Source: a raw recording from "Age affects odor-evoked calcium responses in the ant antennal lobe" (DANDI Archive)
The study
The authors image odour-evoked calcium in the antennal lobe of living clonal raider ants (Ooceraea biroi), to test whether odour coding differs between young, nurse-like ants (about two weeks) and older, forager-like ants (about two months). Ants receive five general odorants, two alarm pheromones or paraffin oil solvent; odours are at 3% or 48%.

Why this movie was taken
It is one trial of many, from a 20-day-old worker of the young group given 48% 4-methyl-3-heptanone, an alarm pheromone, triggered from 2.4 to 7.4 s. GCaMP6s in Orco-positive olfactory sensory axons reports calcium in glomeruli. Right antennal lobe, two-photon; up is lateral, right anterior. Top row: mean of 4 planes 25-70 µm deep; bottom: 4 planes 85-130 µm deep. Left: fluorescence; right: dF/F against the first 3 volumes (dark grey none, brighter a rise, black a fall). 40 volumes, 1.21 s apart, 0-47.18 s; 0.385 µm per pixel. Only 8 of 33 planes are used, so some glomeruli are missed. Planes are aligned in x and y only; depth shifts can cause flicker or lobe-wide mottling, and bleaching slow dimming.

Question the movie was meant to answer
Does calcium in the glomeruli change around the odour, and if so where, when and for how long?

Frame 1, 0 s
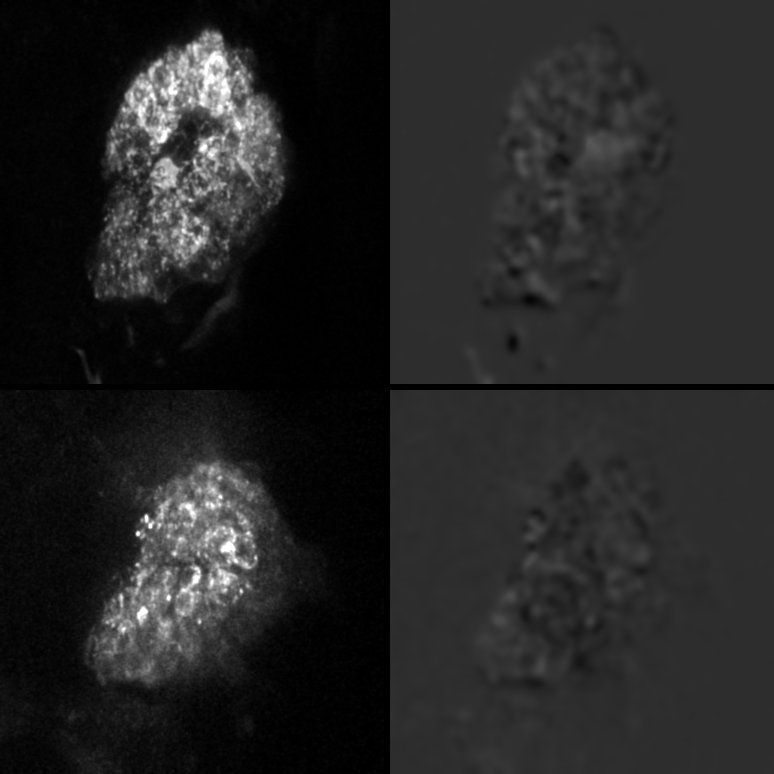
The antennal lobe is the ant's first olfactory relay. Each sensory neuron in the antenna generally expresses one odorant receptor together with the co-receptor Orco, and axons sharing a receptor converge on the same glomerulus, where they synapse with projection neurons and local interneurons. Clonal raider ants have roughly 500 glomeruli. When an odorant opens the receptor channels, spikes reach the axon terminals, calcium enters through voltage-gated channels, and GCaMP6s brightens. The signal here is therefore the input to the lobe, not the processed output. The trial asks which of these inputs carry the alarm pheromone 4-methyl-3-heptanone; earlier work in this species found that alarm pheromones activate only a few glomeruli.

The lobe is now at rest, 2.4 s before the odour. Resting GCaMP6s fluorescence outlines tightly packed axon terminals in both slabs, some as rounded, glomerulus-sized units with bright rims. The dark pocket in the shallow slab is probably neuropil or tract lacking labelled axons, and the thin strands medial to the lobe may be labelled axon bundles. dF/F shows only fine mottling and a faint patch anterior to that pocket. Because this volume belongs to its own baseline, that patch reflects small spontaneous variation or depth movement, not an odour response.

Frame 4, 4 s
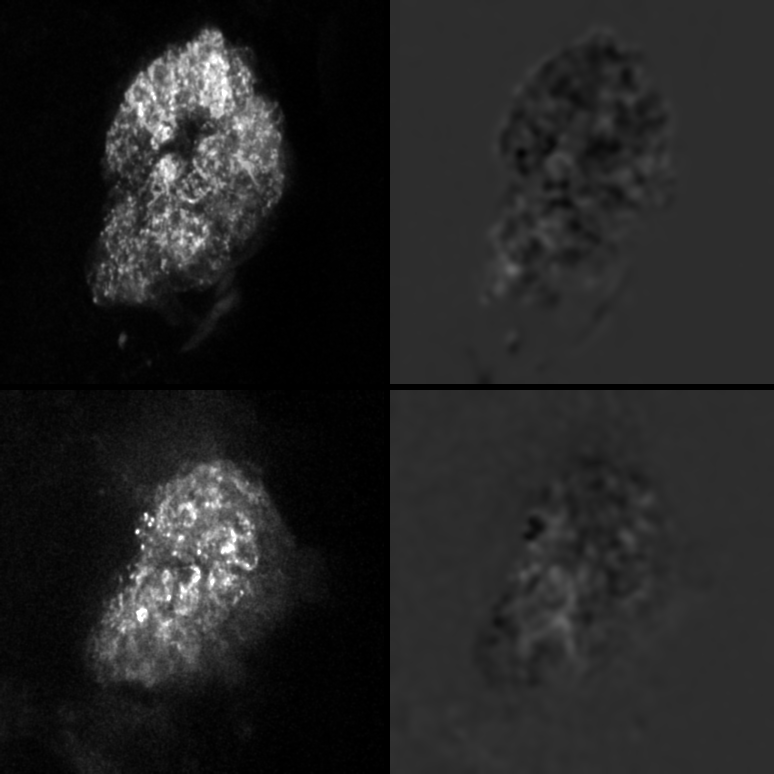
No glomerulus has yet given a clear response, about 1.2 s after the odour was triggered. The broad shallow darkening and the fainter brightening in the medial half of the deep slab are fine-grained and mixed. In the deep slab the rise traces a net of thin lines, like the borders between glomeruli, rather than filling whole units. Together with the altered outlines near the unlabelled pocket and the flickering medial strands, this suggests the lobe shifted slightly in depth. Weak early calcium entry in the deep medial glomeruli remains possible, and would have to strengthen and hold its place to count.

The small bright spot at the posterior-medial edge of the shallow slab was already there when the odour was triggered, so it is unlikely to be odour-driven. The patch anterior to the pocket soon reversed to a dip, supporting its reading as baseline variation. Odour travel to the antenna and the slow rise of GCaMP6s could both delay a response.

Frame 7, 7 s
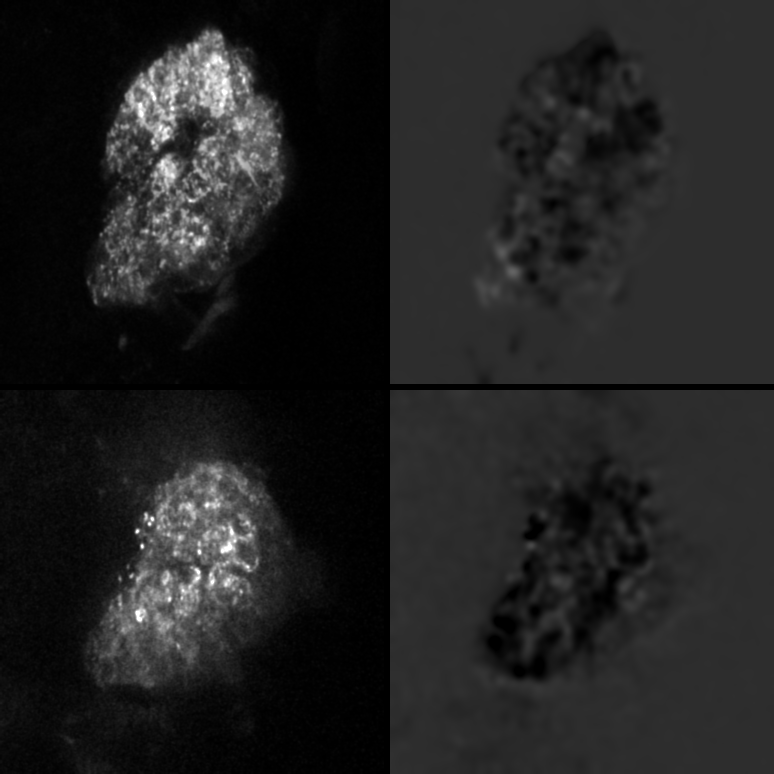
The sensory axons at the posterior-medial corner of the shallow lobe have probably begun to load calcium, almost five seconds after the odour was triggered. Their terminals brighten by about 40% in the latest volume, while the neuropil beside them stays level and the corner itself keeps its place. One volume is not enough to exclude a depth shift, so the rise would have to hold. A faint patch at the deep anterior margin also appears now and is still ambiguous. The weak medial rise in the deep slab neither strengthened nor held its place, which makes early calcium entry there unlikely.

The deep lobe instead darkens abruptly in the latest volume, most strongly along its posterior-medial margin, while some axon-terminal outlines change. Bleaching would not act in a single step, and presynaptic inhibition, though possible, should follow glomerular borders more closely. The lobe has more probably moved in depth, perhaps through muscle or haemolymph movement. Puncta at the deep posterior edge alternate between dips and rises, and spots medial to the shallow lobe flash for one volume, which fits tissue passing through the imaged planes.

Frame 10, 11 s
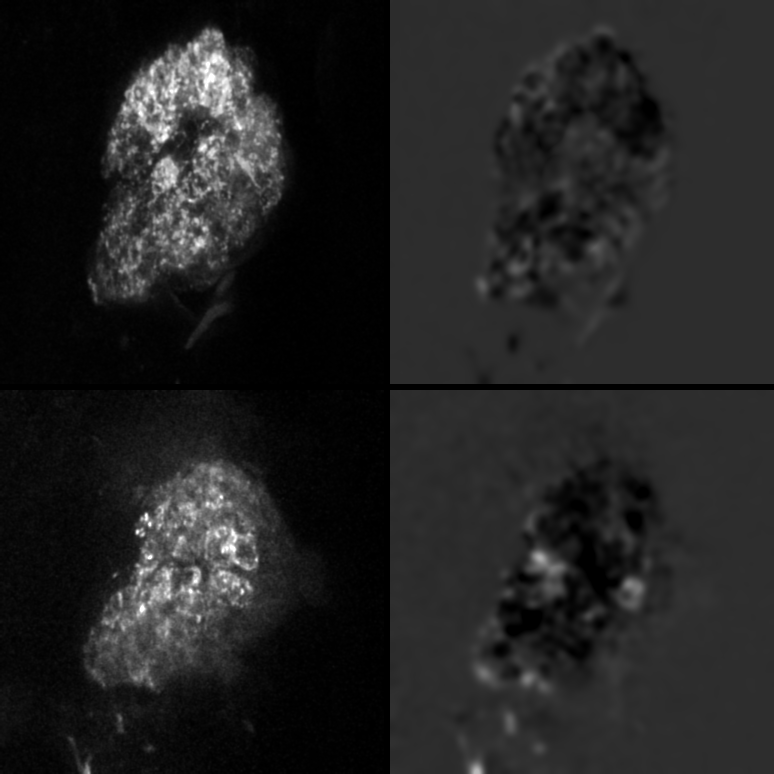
Two small groups of Orco axon terminals now give candidate odour responses. In the shallow lobe, terminals at the posterior-medial corner, forming a strip about 8 µm long, have stayed 45 to 55% brighter than before since 7 s. They hold while the spots medial to them flash and vanish and the neighbouring neuropil does not brighten, so movement is an unlikely cause. At the anterior margin of the deep lobe, the faint patch seen at 7 s was probably the onset of the second: it sharpened into a ring about 11 µm wide by 8 s and has held its place since, strongest at 11 s, while its surroundings darkened.

Both rises become clear only around the end of the odour command. Slow delivery to this antenna could explain the lag, but it is not a fixed delay of the set-up, because a glomerulus in another young ant given the same odour command responded by 5 s. The ring fits calcium entering Orco axon terminals, which in other Hymenoptera concentrate in a glomerulus's outer shell.

The central posterior part of the deep lobe also brightens, but its outline changes from volume to volume, so a response there is only possible. At 11 s the lobe clearly moves again: strands appear medial to its deep part and the deep posterior-medial edge flips from dip to rise. These edge signals are probably not calcium.

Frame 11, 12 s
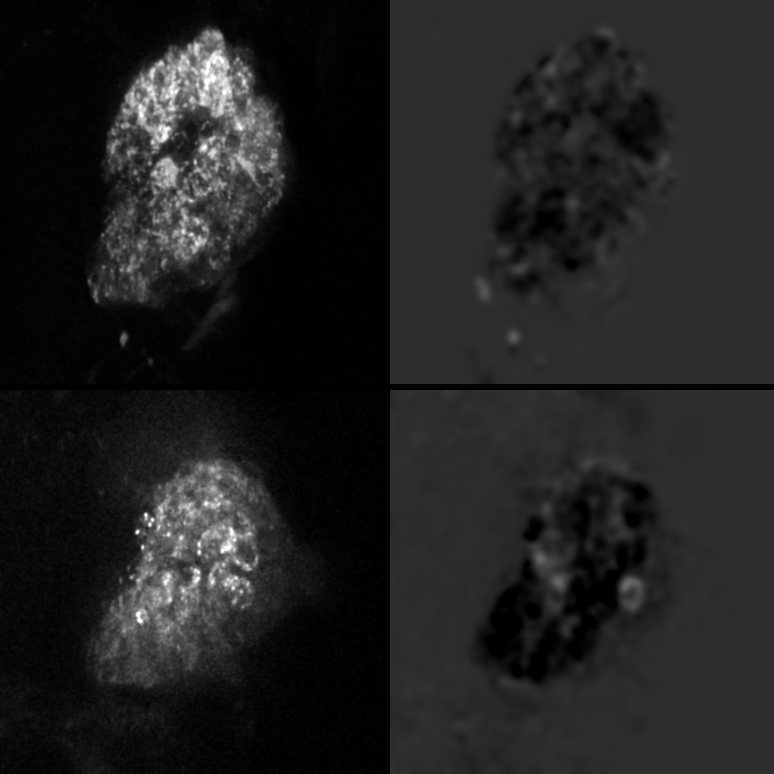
Both candidate groups of axon terminals are still raised nearly 5 s after the odour command ended. The glomerulus at the deep anterior margin keeps its ring around a dimmer core, as at 8 and 10 s, although it is slightly weaker than at 11 s. It stayed about a quarter brighter than its surroundings while the tissue around it changed sharply, which strengthens the case for calcium in its Orco terminals. The corner terminals of the shallow lobe remain about 50% above their starting level. Lingering odour, continued firing or slow GCaMP6s decay could each sustain them. A depth shift to a wider section of a shell-like glomerulus could also leave a ring, but that ring should then waver as the lobe moves.

The lobe did move again. Its deep posterior-medial edge flipped from rise to strong dip, the strands medial to the deep lobe vanished, and a spot reappeared medial to the shallow lobe. The central posterior patch faded and broke into a faint arc and a smaller spot, so a response there remains unproven.

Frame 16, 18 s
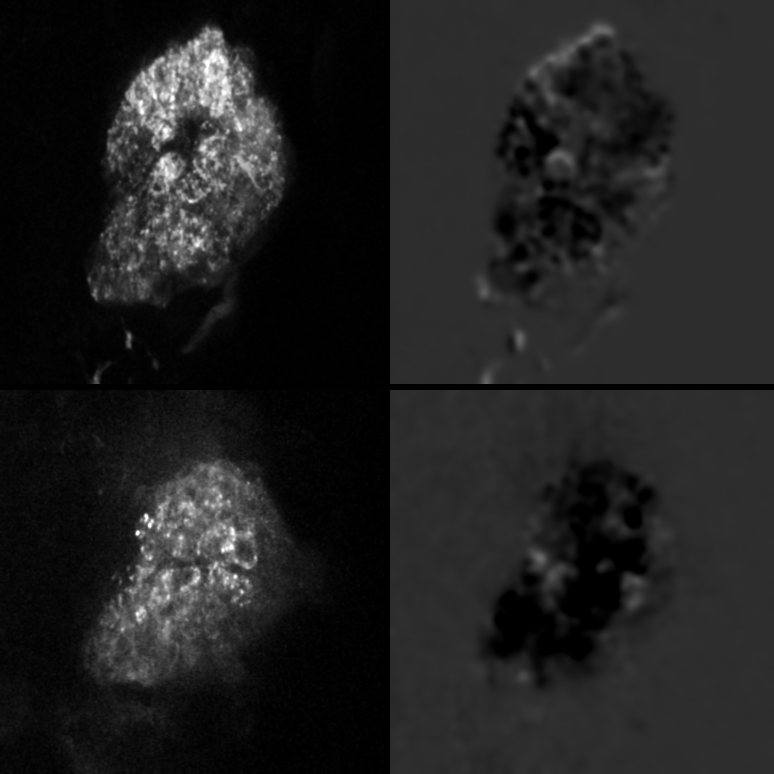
Both candidate responses persist more than 10 s after the odour command ended. The shallow posterior-medial corner terminals have shown no lasting fall since 12 s and at 18 s are still about 65% above their starting level, while the neuropil beside them has dimmed. The deep anterior glomerulus keeps its place and stays about a quarter brighter than its surroundings, apart from a brief dip at 16 s. Its rise above baseline shrinks mainly because the whole deep lobe is dimming, and by 18 s its ring is incomplete. Persistence this long exceeds GCaMP6s decay alone, so lingering pheromone or continued axon firing probably contributes. Depth shifts probably also shape the ring, whose outline wavers as the lobe moves.

The central posterior patch stays in roughly one area but was brightest at 13 s, when the deep posterior-medial edge and medial spots also flashed; a response there is still only possible.

At 18 s the lobe moves again: medial strands reappear, the shallow lateral margin brightens and the unlabelled pocket changes outline. A rounded rise beside that pocket appears in the same volume, so it is probably a resting glomerulus brought into view, unless it persists. Deep darkening strengthened overall, probably through bleaching plus some defocus.

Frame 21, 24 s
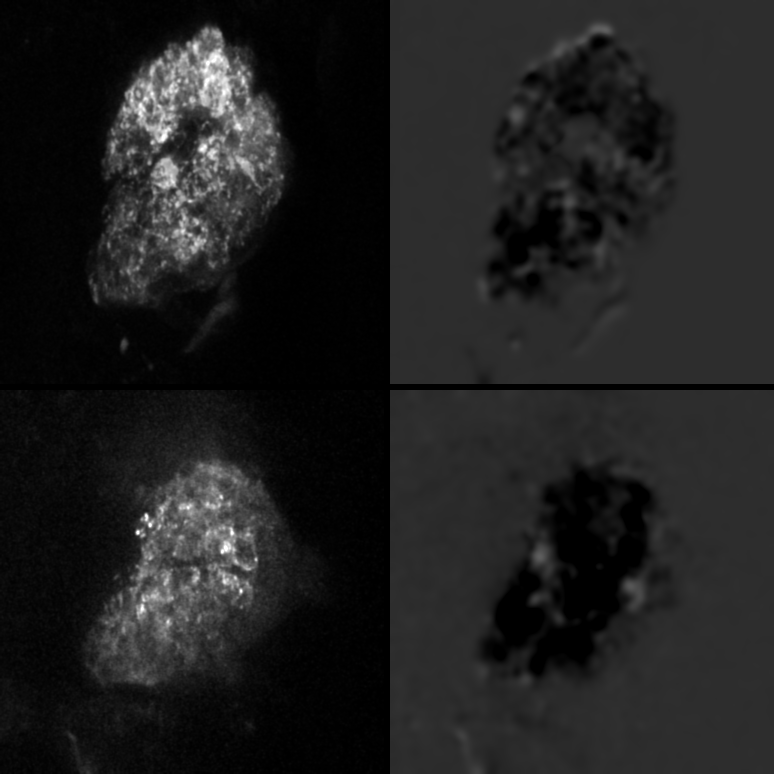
The deep anterior glomerulus has not returned to baseline nearly 17 s after the odour command ended. Its rise weakens at 19 s, is compact again by 21 s, when it stands furthest above its dimming surroundings, and remains at 24 s. GCaMP6s decay alone is unlikely to last that long. Lingering pheromone or continued firing of its Orco axons could sustain calcium; in another young ant given the same odour, one strongly responding glomerulus stayed raised for more than 30 s, so persistence does not by itself argue for movement. A depth offset may still alter the size of the rise from volume to volume. The shallow posterior-medial corner terminals have partly declined, from about 65% above their starting level at 18 s to about 20% at 22 to 24 s.

The lobe is clearly still moving in depth. At 19 s the strands medial to the shallow lobe vanish as others appear medial to the deep lobe, and a deep strand is visible again at 24 s. The rounded rise beside the unlabelled pocket and the shallow lateral brightening both fade by 19 s, supporting movement. The central posterior patch has thinned to fragments, weakening the case for a response there.

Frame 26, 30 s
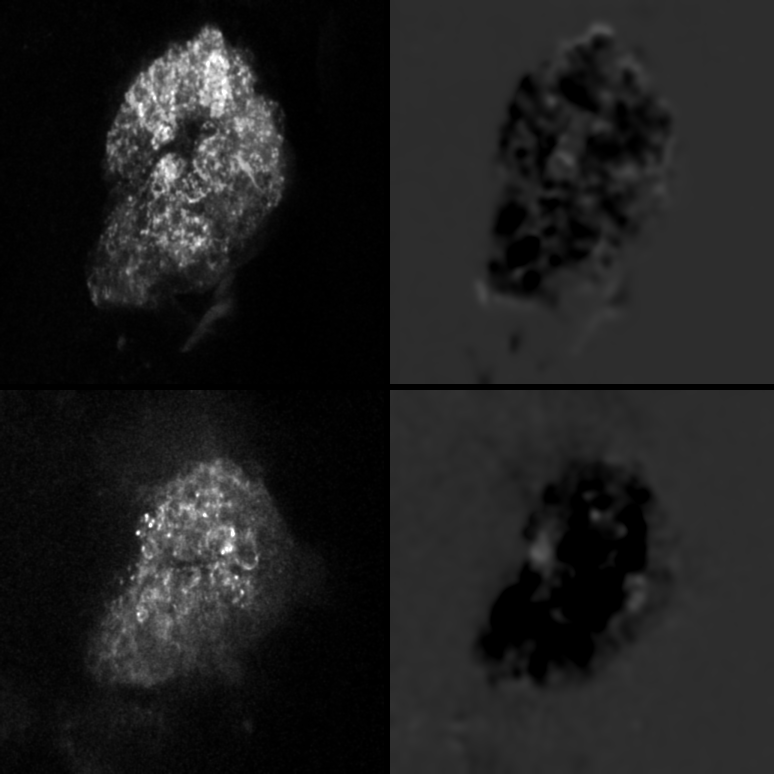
Both candidate sites remain weakly raised nearly 23 s after the odour command ended. The deep anterior glomerulus fades and sharpens again without settling, and at 30 s is a faint, partial ring still about a fifth brighter than its dimming surroundings. The shallow posterior-medial corner terminals stay about 30% above their starting level from 25 to 30 s while neighbouring neuropil is a third dimmer than at rest. Lingering pheromone or continued firing of these Orco axons could explain both. Bleaching of the surrounding lobe makes the remaining calcium hard to measure, and depth shifts probably account for some of the unevenness.

Movement clearly continues. Strands flash medial to the shallow lobe at 25 s while the deep strand vanishes. At 30 s the shallow axon terminals take on new ring-like outlines around the unlabelled pocket, and a rounded rise returns beside it, as during the 18 s movement, so resting glomeruli are probably being brought into view. A small shallow posterior rise at 28 and 29 s disappears with this shift. The central posterior deep patch becomes compact again in the same volume, so it probably tracks depth too. No new odour response is convincing.

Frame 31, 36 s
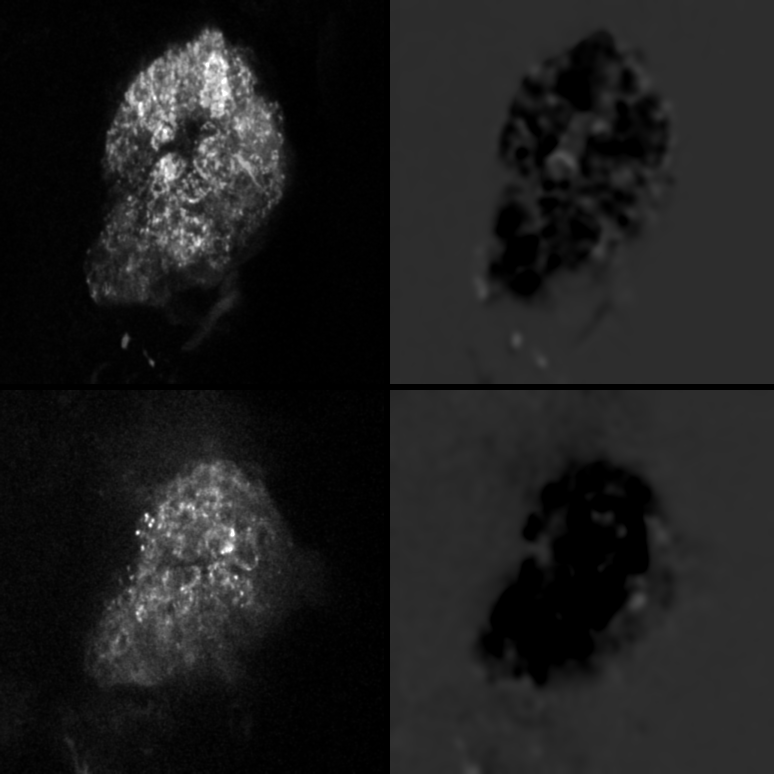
The deep anterior glomerulus has lost most of its apparent calcium rise, though not in one smooth decline. Its partial ring is barely visible at 33 s, when the deep lobe's outline shifts, and by 36 s only a small spot with a faint surround remains, almost 29 s after the odour command ended. Slow calcium clearance may contribute, but a rise that nearly vanishes and then partly returns is probably shaped by depth. The shallow posterior-medial corner terminals also settle, to 10 or 15% above their starting level by 33 to 35 s, with a brief rebound at 36 s as the lobe shifts.

The shallow lobe seems to move back and forth between depths. The rounded rise beside the unlabelled pocket disappears at 31 s and returns as a ring at 36 s, along with axon-terminal outlines like those at 30 s. Other shallow patches, including one anterior to the pocket, rise at 34 and 35 s and then fade, so resting glomeruli probably pass through the planes. The central posterior deep patch is gone by 36 s, further weakening the case for a response there.

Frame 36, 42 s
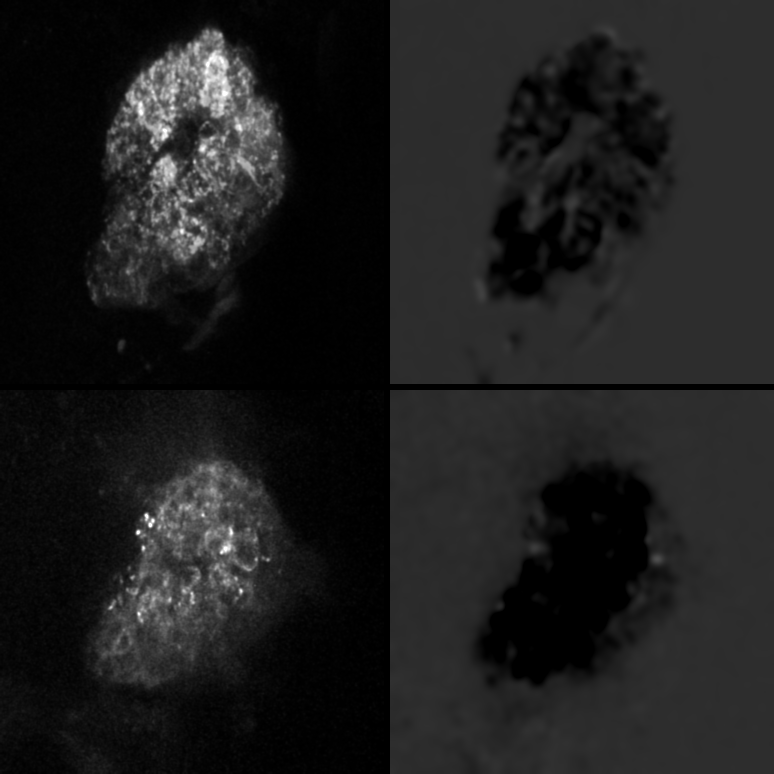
The candidate glomerulus at the deep anterior margin no longer shows a distinct calcium rise. The spot left at 36 s faded into its faint surround and did not rebuild a ring by 42 s, nearly 35 s after the odour command ended. Its Orco axon terminals may have cleared their calcium, but with the deep lobe still strongly dark, lost depth alignment or bleaching could hide a small remaining signal. A spot farther lateral along that margin matches a single bright punctum, so it is not the same glomerulus returning. The shallow posterior-medial corner terminals are only about 15% above their starting level, though their neighbours are some 40% dimmer than at rest, so a little calcium may remain there.

The shallow lobe is still shifting. The ring beside the unlabelled pocket vanished by 38 s, which supports a resting glomerulus leaving the planes; medial spots flipped from rise to dip by 39 s, and an anterior-medial strand flashed at 41 s. Central shallow neuropil also darkens less than at 36 s. Bleaching would not readily reverse this way, so part of the earlier dip was probably movement. No new odour response is convincing.

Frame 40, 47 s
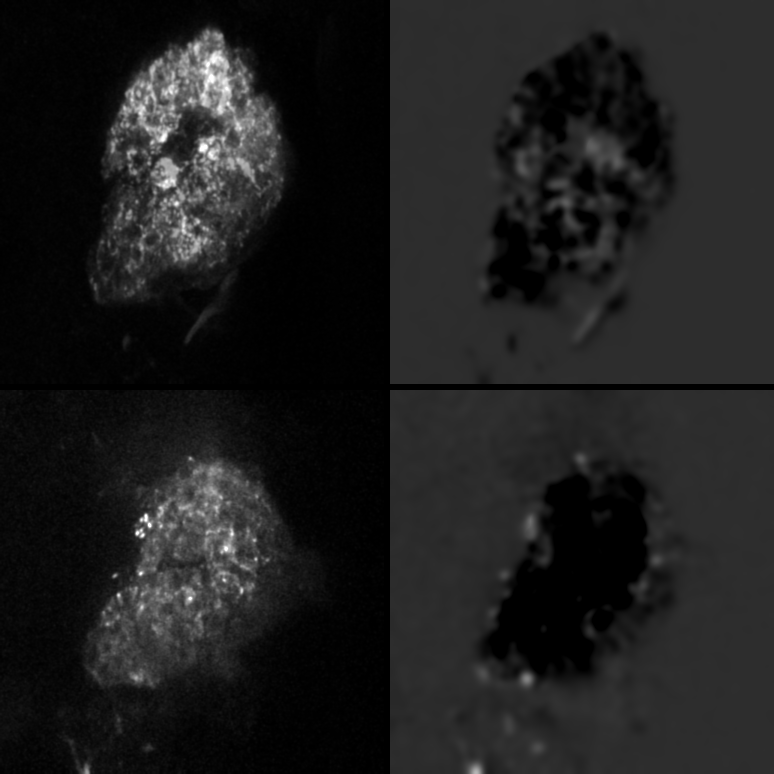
No glomerulus gives a convincing new odour response as the trial ends, almost 40 s after the odour command stopped. The deep anterior candidate has not rebuilt its ring, and the shallow posterior-medial corner terminals are back near their starting level. The lobe is moving in depth again. The strand medial to the shallow lobe appears at 44 s, fades at 45 s and returns at 46 and 47 s. A rise beside the unlabelled pocket, accompanied by bright puncta, returns with it while the pocket changes outline. Because a similar rise accompanied the earlier shifts, it is probably resting axon terminals entering the planes. Strands and spots also appear beyond the deep posterior-medial edge by 47 s, while ring-like outlines inside the deep lobe fade.

Across the trial, the best evidence for calcium entry is at two sites: axon terminals at the shallow posterior-medial corner, raised from 7 s and high until about 18 s, and the deep anterior glomerulus, clear from about 8 s. Both then faded unevenly over the next 15 to 25 s. In another trial of the same ant with the same odour, both places rose again from about 7 to 8 s, which supports odour responses. Movement and bleaching prevent a firm duration, and paraffin-oil trials would still be needed to prove that the pheromone drives them.

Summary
In the antennal lobe, Orco-positive sensory axons carry odour input into glomeruli. When they fire, calcium enters their terminals and GCaMP6s brightens. At rest (0 s) these terminals filled both slabs, and nothing convincing changed for most of the pheromone command (2.4 to 7.4 s). Two small sites then responded. Terminals at the posterior-medial corner of the shallow lobe brightened by about 40% at 7 s, stayed 40 to 65% up until about 18 s, and declined unevenly to their starting level by 44 to 47 s. One glomerulus at the deep anterior margin went from a faint patch at 7 s to a closed ring by 8 s, peaked at about 11 s, stayed above its dimming surroundings past 24 s, was a small remnant at 36 s and was no longer distinct by 42 s. The lobe also moved repeatedly in depth, bringing medial strands and resting terminals in and out of view. The deep neuropil lost about a third of its fluorescence, the shallow less than a fifth, probably through bleaching plus depth offsets. Most glomeruli showed no sustained rise, which fits earlier reports of sparse alarm-pheromone input in this species, although much of the lobe was not displayed.

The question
The movie answers it in part. Calcium probably rose at two sites, starting around the end of the odour command: the shallow posterior-medial corner (7 and 18 s frames) and the deep anterior glomerulus (11 s frame), both with tails to roughly 30 to 36 s. Both held their place while medial strands came and went, which favours calcium over movement. A second trial of this ant with the same odour raised the same two places from about 7 to 8 s, despite a large early brain movement that spoiled its baseline. With the related pheromone 4-methyl-3-heptanol, the deep anterior site did not respond, the corner changed little, and a different shallow medial site rose. A further response in the central posterior deep lobe (11 and 18 s) is doubtful, and rises beside the shallow pocket (18 and 36 s) are probably movement. Exact duration remains uncertain, and no solvent trial of this ant was available to prove odour specificity.

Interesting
1. The deep candidate brightened as a ring around a dimmer core. Its Orco terminals may be concentrated in an outer shell, with other partners inside. Confidence is moderate, because shifting depth alters outlines. Depth-corrected volumes and co-labelling of sensory axons and projection neurons would test this.

2. Both responses outlast the 5 s command by more than 10 s and begin late. Another young ant given the same odour responded by 5 s, in the posterior-medial deep lobe, and stayed raised for over 30 s. Lingering pheromone at the antenna or continued axon firing could sustain calcium, and delivery may differ between ants. Confidence in persistence is moderate. Measuring odour at the antenna with a photoionisation detector, alongside antennal recordings, would separate these.

3. The lobe seems to revisit a few positions: 11 s resembles 13 and 17 s in the deep slab, and 18 s resembles 36 s in the shallow slab. Muscle contraction or haemolymph pumping could drive this. I am fairly sure of the movement but not its cause, nor of any link to alarm arousal. Muscle recordings during pheromone, solvent and no-odour trials would help.

